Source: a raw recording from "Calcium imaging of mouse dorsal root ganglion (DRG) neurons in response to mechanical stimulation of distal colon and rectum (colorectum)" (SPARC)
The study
The authors image sensory neurons in mouse dorsal root ganglia (DRG, T12 to S1), kept alive ex vivo and still connected to the distal colon and rectum, to map where colorectal neurons sit and which mechanical or chemical stimuli they respond to.

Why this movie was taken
It is one of many recordings, not chosen for what it shows. It films the T12 ganglion of mouse 20201008 (saline group) during graded colorectal distension, steps from 15 to 60 mmHg (stimulus read from the file name; "Lyr2" is probably a second focal layer). VGLUT2 neurons express GCaMP6f, brighter when calcium rises; widefield. Left: fluorescence as deposited, reduced. Right: same field, aligned, each spot's rise over baseline relative to its surroundings (black none, white 6%), lightly smoothed in space and time. It hides field-wide changes; focus shifts, movement or debris can light it up, and rings or crescents during shifts are probably dust. Only a small share of neurons serve the colon. 175 frames, one kept in 7 of 1225, so brief events can be missed. No time stamps, scale or stimulus times; complete recordings in this series last about 30 to 35 s.

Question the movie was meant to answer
Do any neurons in this ganglion change their calcium signal during colorectal distension, and if so where and when?

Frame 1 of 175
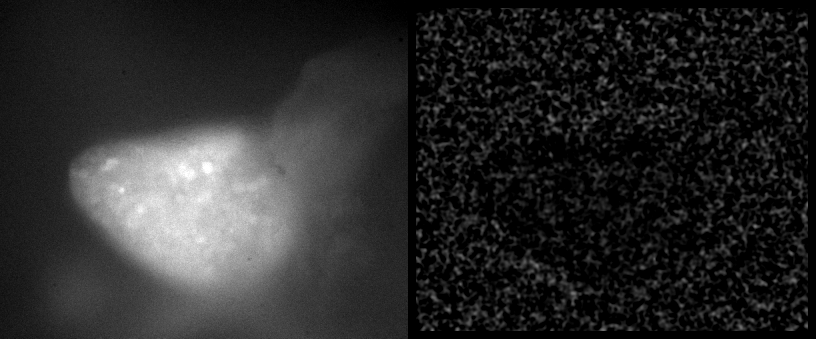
The T12 dorsal root ganglion is a cluster of sensory cell bodies, each with one axon that splits toward the periphery and the spinal cord. Only a small share of these neurons reach the colon and rectum; most serve skin, muscle or other viscera. When distension stretches the gut wall, mechanically gated channels in the endings of stretch-sensitive afferents depolarise them, and spikes travel up the axon. Spikes that invade the soma open voltage-gated calcium channels, and calcium binding brightens GCaMP6f in the VGLUT2 neurons. Pressure steps from 15 to 60 mmHg should therefore show which somata are recruited and at what threshold, though low-rate firing may raise calcium too little to detect.

At the start, the ganglion shows no neuron rising above its baseline: the change map holds only fine-grained noise, weaker over the brightly labelled ganglion than outside it. A handful of somata, near the tapered end and along one margin, already outshine the diffuse glow of packed and out-of-focus neighbours. Their brightness probably reflects strong GCaMP expression, sharper focus or raised resting calcium, perhaps from injury during dissection; one frame cannot separate these, and brightness alone does not identify colonic neurons. The dimmer tissue beyond the broad end is probably nerve or root, where axons run.

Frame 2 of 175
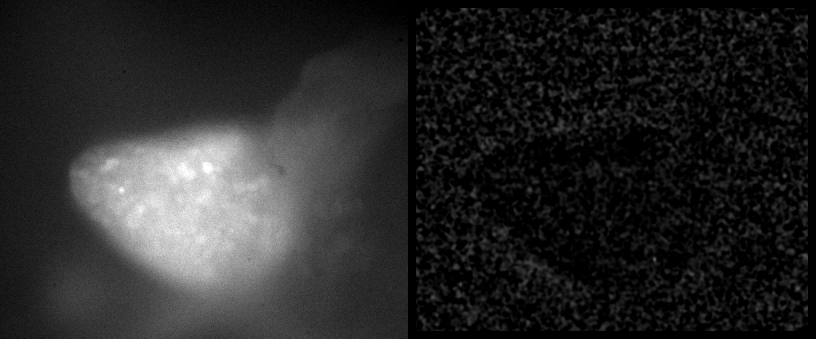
The ganglion's neurons stay at baseline: no soma-sized rise appears in the change map, and the same few bright cell bodies near the tapered end and along the margin keep their brightness. If this recording has the usual length for the series, only about 0.2 s has passed, so the steady glow of those cells shows no fresh burst of calcium entry but cannot yet separate high resting calcium from strong GCaMP expression.

The faint band along the ganglion's lower edge was already there and follows the tissue border rather than any cell, so it is probably slight movement or background light. The single tiny point in the lower ganglion is smaller than a soma and sits on a dark speck, probably dust. Whether distension has begun is unknown, so this quiet says nothing yet about colonic input to T12.

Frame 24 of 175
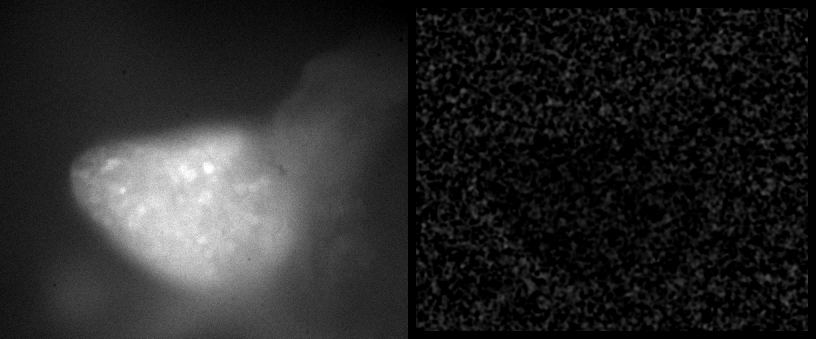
The ganglion's neurons are still at baseline, roughly 4 to 5 s in if the recording has the usual length, with one possible exception. A soma-sized spot deep in the broad end brightens by about 1 to 2% and is gone again within about half a second, most clearly around frame 9, about 1.5 to 2 s in, with a weaker hint a second earlier. A few spikes in one neuron could do this, but the ganglion was settling by a fraction of a soma width at that moment, so it stays tentative. No rise persists anywhere. In DRG somata GCaMP6f signals after spikes usually take 1 to 2 s to return to baseline (PMC6513768), and kept frames are probably about 0.2 s apart, so a strong burst in a focused cell should have shown. Firing in deep, blurred cells could still go undetected.

The bright somata near the tapered end and along the margin hold their glow, which argues against a decaying transient and fits stable GCaMP expression or steadily raised calcium. The weak band along the lower edge has faded as the ganglion shifted very slightly, supporting movement rather than calcium entry. Either distension has not begun, or the pressure so far recruits no sustained response here.

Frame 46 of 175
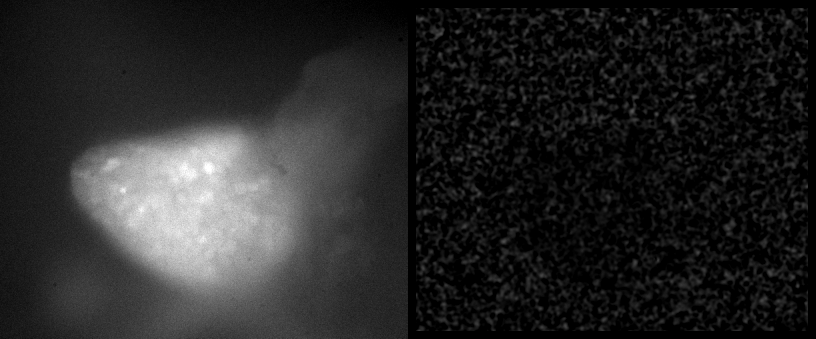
The ganglion's neurons remain at baseline about a quarter of the way through, roughly 8 to 9 s if the recording has the usual length. No soma-sized rise appears and persists, and the bright cells near the tapered end and along the margin neither brighten nor fade. Their glow over these seconds further favours stable GCaMP expression or steady resting calcium over the tail of a burst. A weak band briefly follows the ganglion's upper edge and disappears; it outlines no cell, so slight movement is more likely than calcium entry.

If distension is already under way, this silence would not be surprising. In mouse, splanchnic colonic somata lie in T10 to L1, and stretch-responsive muscular afferents are rarer there than in the pelvic supply that enters lower ganglia (PMC6288476). Tracing from the distal colon labels L6 most heavily and finds only a few scattered cells at T10 to T12 (PMC11263295). This focal layer may therefore hold few or no colonic somata, or only ones needing higher pressure. With stimulus timing unknown, these remain guesses.

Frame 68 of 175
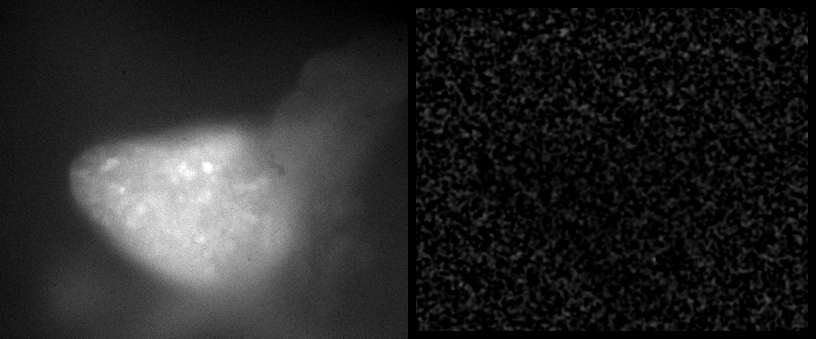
One neuron near the ganglion's upper margin, toward the broad end, starts to take up calcium, the first persistent response here. Its brightness leaves baseline at about frame 54, roughly 9 to 11 s in if the recording has the usual length, climbs over about 1 s and then holds near 2 to 2.5% above its surroundings to the end of the interval. The spot is faint in the change map because out-of-focus glow dilutes it, but it lies beside the bright somata of that margin rather than on them, and neighbouring points along the margin stay flat. A rise that climbs and then holds suggests repeated spikes whose calcium entry soon balances clearance.

A second soma-sized spot, deeper in the broad end, brightens for about half a second near frame 62 and is gone. It could be one or a few spikes in another neuron, but one such event is weak evidence. All other neurons, including the brightest, remain at baseline.

The ganglion shifts slightly toward its tapered end late in the interval, about 2 s after the upper neuron began to rise, so that movement cannot have caused the onset. Recruitment of a stretch-sensitive afferent would fit, as would spontaneous firing; stimulus times are unknown.

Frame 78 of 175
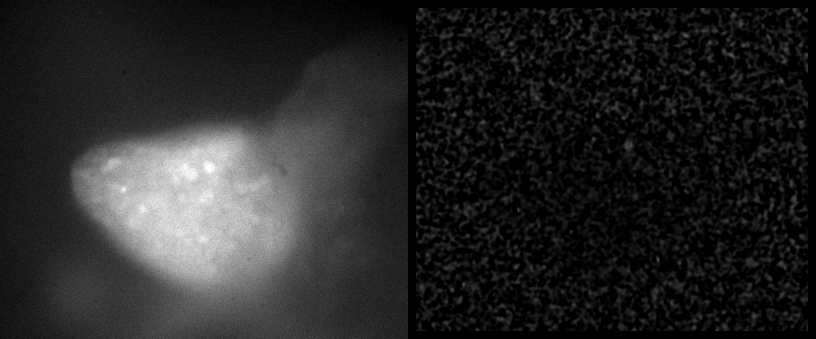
The neuron near the upper margin, toward the broad end, keeps its calcium raised, now about 13 to 15 s in if the recording has the usual length. Its signal has stayed near 2 to 3% above its surroundings for roughly 4 s since onset, with short dips that fall back only part of the way. A single burst would have largely decayed over that time, so the cell is probably still firing at a modest or irregular rate, each few spikes topping up calcium as it is cleared. The spot remains dim in the change map, which fits a slightly out-of-focus or weakly expressing soma.

The spot deeper in the broad end brightens again near frame 71, once more for only about half a second. The return at the same place, about 1.5 to 2 s after the last event, makes a sparsely firing neuron more likely than noise.

The ganglion begins to jitter late in the interval, but the brighter neighbours do not light up and the upper neuron was already raised, so movement is a poor explanation for either cell. A link to colonic stretch is unproven without stimulus times.

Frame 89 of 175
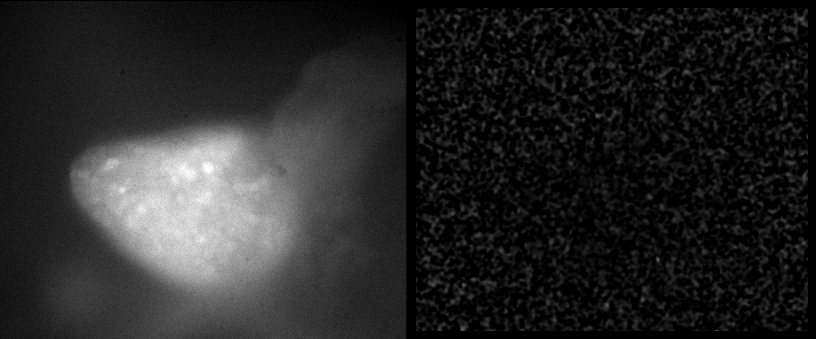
The upper-margin neuron holds its calcium near its highest level so far until about frame 87, then slows or stops firing and clears much of it. The signal falls from nearly 3% to about 1% above its surroundings in roughly 0.7 to 0.8 s, a plausible pace for GCaMP6f unbinding and calcium extrusion after a few spikes. Its raised phase has lasted about 5.5 to 6.5 s. In an earlier study of this kind of preparation each pressure step lasted 5 s (PMC6513768), so one step could account for it, but no stimulus times are given here. The ganglion is jittering back and forth by a fraction of a soma during the fall; across the recorded jitter the cell's brightness does not follow position, which favours a real drop in calcium, although a focus change may sharpen it.

The neuron deeper in the broad end brightens a third time in this run, near frame 80, again for about half a second. Events recurring every 1.5 to 2 s at one soma-sized spot look like isolated spikes or tiny bursts, each cleared before the next, unlike the summed calcium of the upper cell.

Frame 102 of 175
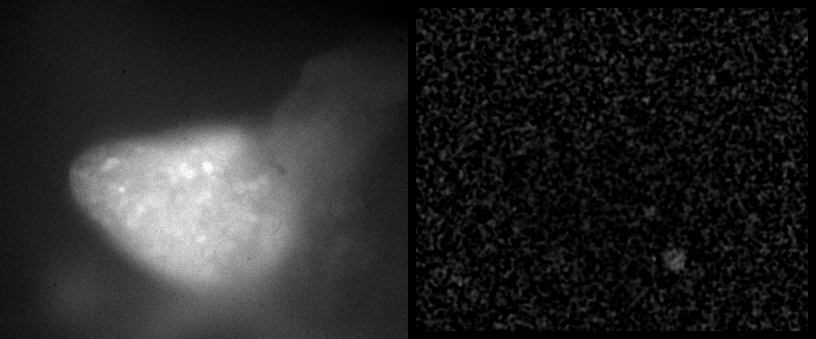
A neuron at the lower margin of the broad end is taking up calcium. Its soma-sized patch is just above noise at first, then steepens from about frame 95 and strengthens without falling back, ending near 17 to 20 s if the recording has the usual length. By now it is about 3% brighter than its surroundings, a little over a quarter of the change map's scale, small probably because out-of-focus glow dilutes it. A single brief burst should peak sooner, so a climb of more than 2 s suggests continuing spikes whose calcium sums faster than it is cleared. The patch is filled and separate from the dust-like point beside it, and the bright somata stay quiet, which argues against movement.

The upper-margin neuron partly regains its calcium, returning to roughly 2.5% for about a second before sagging again, so its firing probably resumed briefly.

The neuron deeper in the broad end brightens near frames 91 and 101, about 2 s apart, keeping its sparse rhythm. Three cells are therefore behaving differently at once: one summing, one waning and one firing in isolated events. Recruitment of the lower cell at a higher pressure than the upper one would fit; independent firing remains possible.

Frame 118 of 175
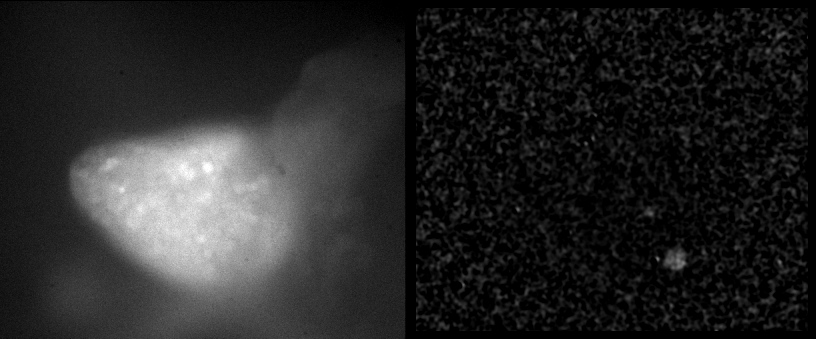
The neuron at the lower margin of the broad end keeps its calcium raised instead of clearing it. Its filled, soma-sized signal grows from about 3 to 4% above its surroundings, most of it within the first second, and then holds, reaching about 20 to 24 s if the recording has the usual length. The near-plateau suggests that spikes continue and calcium entry now roughly balances extrusion. In other work, slowly adapting gut afferents fire this way under held pressure, although mitochondrial release of stored calcium could also prolong a signal after strong firing.

The upper-margin neuron sinks to a low level and briefly reaches baseline near frame 115, so its first period of activity has ended; a small rise follows at once.

The neuron deeper in the broad end brightens near frames 111 and 117, the second event its largest and the shortest wait so far, about 1 s. Seven such events since frame 62, otherwise 1.5 to 2.2 s apart, each rising within a kept frame or two and gone in about half a second, make a third active neuron probable. In this kind of preparation single spikes can be resolved at such low rates (PMC6513768), so each may be one or a few spikes. The ganglion's slight shifts do not track these events.

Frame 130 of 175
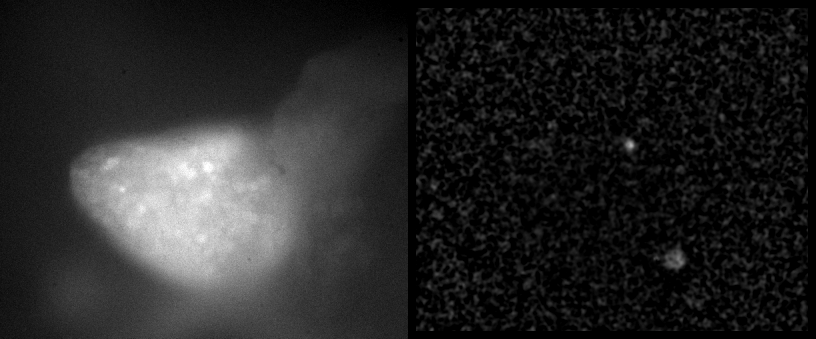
The upper-margin neuron, the first cell to respond, is recruited again and harder. Its signal steps up to about 2% early in the interval, waits there for about a second, then climbs from 2 to more than 5% above its surroundings in roughly 0.8 to 0.9 s, ending near 22 to 26 s if the recording has the usual length. The compact spot sits on the earlier one to within a small fraction of a soma, so it is almost certainly the same cell. It is now brighter than the lower-margin neuron and covers a smaller area, probably a smaller or shallower soma with less blur. The bright somata beside it do not light up, which favours a burst of spikes over movement, although a small focus change could contribute to the sharpening.

The lower-margin neuron stays on its plateau near 4%. The upper cell began its first response before the lower one and now fires more strongly than before; a new pressure step adding to an already recruited afferent could explain this, as could independent bursts.

The neuron deeper in the broad end stays silent after its last event at the start of the interval. Why it stops as the upper cell accelerates cannot be told from one coincidence.

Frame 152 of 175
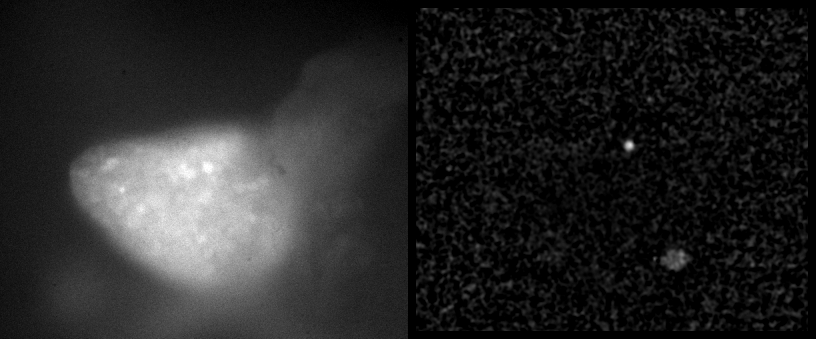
Both responding margin neurons keep their calcium raised, now probably 26 to 30 s in if the recording has the usual length. The upper-margin cell, after its fast climb, creeps from about 5.5 to more than 7% above its surroundings over roughly 4 s with a small dip midway, ending as a compact, soma-sized signal. A single burst should have decayed visibly by now, so spikes probably continue, with entry at or slightly above clearance. The persistence also weakens the idea that a passing focus change produced this rise, though a lasting one is harder to exclude.

The lower-margin neuron holds its plateau near 4%, with no sign of slowing. Its broader, dimmer patch fits a deeper, blurred soma.

The neuron deeper in the broad end makes no further events, no new neuron rises and persists, and the bright somata stay quiet. Two cells with different onsets and sustained signals resemble slowly adapting afferents with different stretch thresholds, but without stimulus times, ongoing spontaneous firing or slow calcium clearance remain possible.

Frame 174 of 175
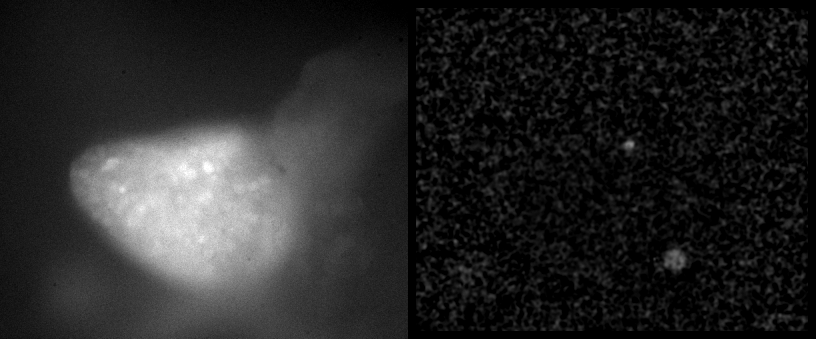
The upper-margin neuron slows its firing and clears about half of its raised calcium, while the lower-margin neuron keeps its plateau to the end, probably 30 to 35 s in. The upper signal is highest near frame 153, then falls from about 7 to 3.7% above its surroundings over roughly 2.2 to 2.6 s, steepest in the last second of that fall. It then levels off and creeps up a little, still above the level of its first response. A fall that stops halfway suggests a lower firing rate rather than silence, though slow clearance could also leave a tail. Adaptation to held stretch or falling pressure could explain the drop, as could the end of a spontaneous burst.

Since the lower signal does not fall too, a shared loss of calcium entry is unlikely; that cell may adapt more slowly or clear calcium less quickly. Its patch is a round disc much wider than the sharp somata, which fits a defocused cell. In the companion recording of this ganglion at another focal layer, a patch on the same tissue also rises and then fades, displaced with the ganglion while fixed dust stays put, so dust on the optics is not the explanation.

In all, two neurons probably gave sustained responses in this layer and a third fired sparsely. Without stimulus times, none can be confirmed as colonic.

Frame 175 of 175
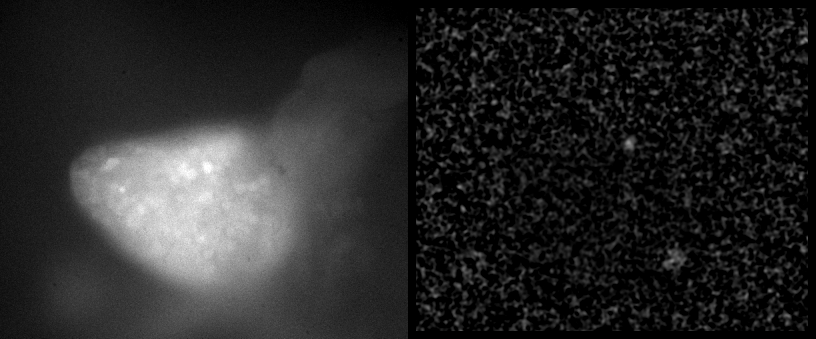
Both margin neurons still hold raised calcium as the recording ends, with no change beyond noise over this last step, about 0.2 s if the recording has the usual length. The upper-margin cell keeps more than half of its highest level, so it is far from baseline and may still be firing. The lower-margin cell's patch looks more ragged, but noise rises across the whole field at once, probably because the last frame has fewer neighbours to average with, and its fluorescence is unchanged, so this is not evidence of clearance. The sparsely firing neuron deeper in the broad end stays quiet.

Because the movie stops before either cell recovers fully, the lower-margin neuron's decay is never seen. A return to baseline when pressure was released would have helped tie it to stretch. The record therefore supports two probable sustained responders and one probable sparse one among many silent neurons, with distension as a plausible but untested cause.

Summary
The T12 ganglion holds sensory cell bodies whose axons link peripheral tissue to the spinal cord. Gut stretch can drive spikes into colonic somata, where calcium entry brightens GCaMP6f. Assuming the usual 30 to 35 s recording, nearly all neurons here showed no detectable rise throughout. A neuron near the upper margin rose first, from about frame 54 (9 to 11 s), held 2 to 3% above its surroundings until about frame 87, dipped, partly recovered and reached baseline near frame 115. A neuron at the lower margin of the broad end took up calcium from about frame 86 (15 to 17 s), was clear by frame 102, and held a plateau near 4% to the end, suggesting that continued entry balanced clearance. The upper neuron then rose again and harder, clear by frame 130 (22 to 26 s), passed 7% near frame 153, and fell to about half by frame 166, where it stayed. A third, deeper in the broad end, gave seven brief events between frames 62 and 118, then fell silent. The brightest somata never rose, so their glow probably reflects stable expression or resting calcium.

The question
Partly answered. Two neurons probably gave sustained calcium rises: one near the upper margin (frames 54 to about 114, and 117 to the end) and one at the lower margin of the broad end (about frame 86 to the end). A third, deeper in the broad end, probably fired sparsely (frames 62 to 118, perhaps also near frame 9). Frames 1 and 46 show none of them raised. Their fixed positions, separate time courses and lack of correlation with the small shifts argue against movement. In the companion T12 recording at another focal layer, rises on the same tissue recur for the upper and lower cells, displaced with the ganglion rather than with fixed dust. There the upper cell also comes first, at a similar time (about frame 58), and both fade before the end. That repeat makes an evoked response more likely than chance firing, but neither movie shows that distension caused it: stimulus times are missing and both margin cells are still raised when this one ends. Thresholds cannot be assigned, and deep, weak or very brief responses may have been missed.

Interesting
1. The upper neuron begins about 5 to 6 s before the lower one, then fires harder later. It may have a lower stretch threshold and grade its firing with pressure, or fire independently. I am fairly sure of the order, unsure of the cause. Its first raised phase lasts about 5.5 to 6.5 s, close to the 5 s steps of an earlier study of this kind of preparation (PMC6513768). Repeating the steps with a synchronised pressure trace, plus retrograde tracer in the colon, would test both threshold and target.

2. The upper neuron loses about half its signal over roughly 2.2 to 2.6 s while the lower one keeps its own. This could mean faster adaptation, or better calcium clearance. I am fairly sure of the difference, but blur affects the comparison. Long held steps with somatic or axonal spike recording, then a fixed electrical train to each cell, would separate firing from clearance.

3. The third neuron's events last about half a second and mostly recur every 1.5 to 2.2 s, then stop as the upper cell's second rise begins. They may be single spikes of a slow discharge, evoked or spontaneous. I am fairly confident of the events, because no quiet spot repeats them, and unsure of their cause. Full-rate traces from that soma, with undistended control recordings, would show whether each is one spike and whether the rhythm needs stretch.

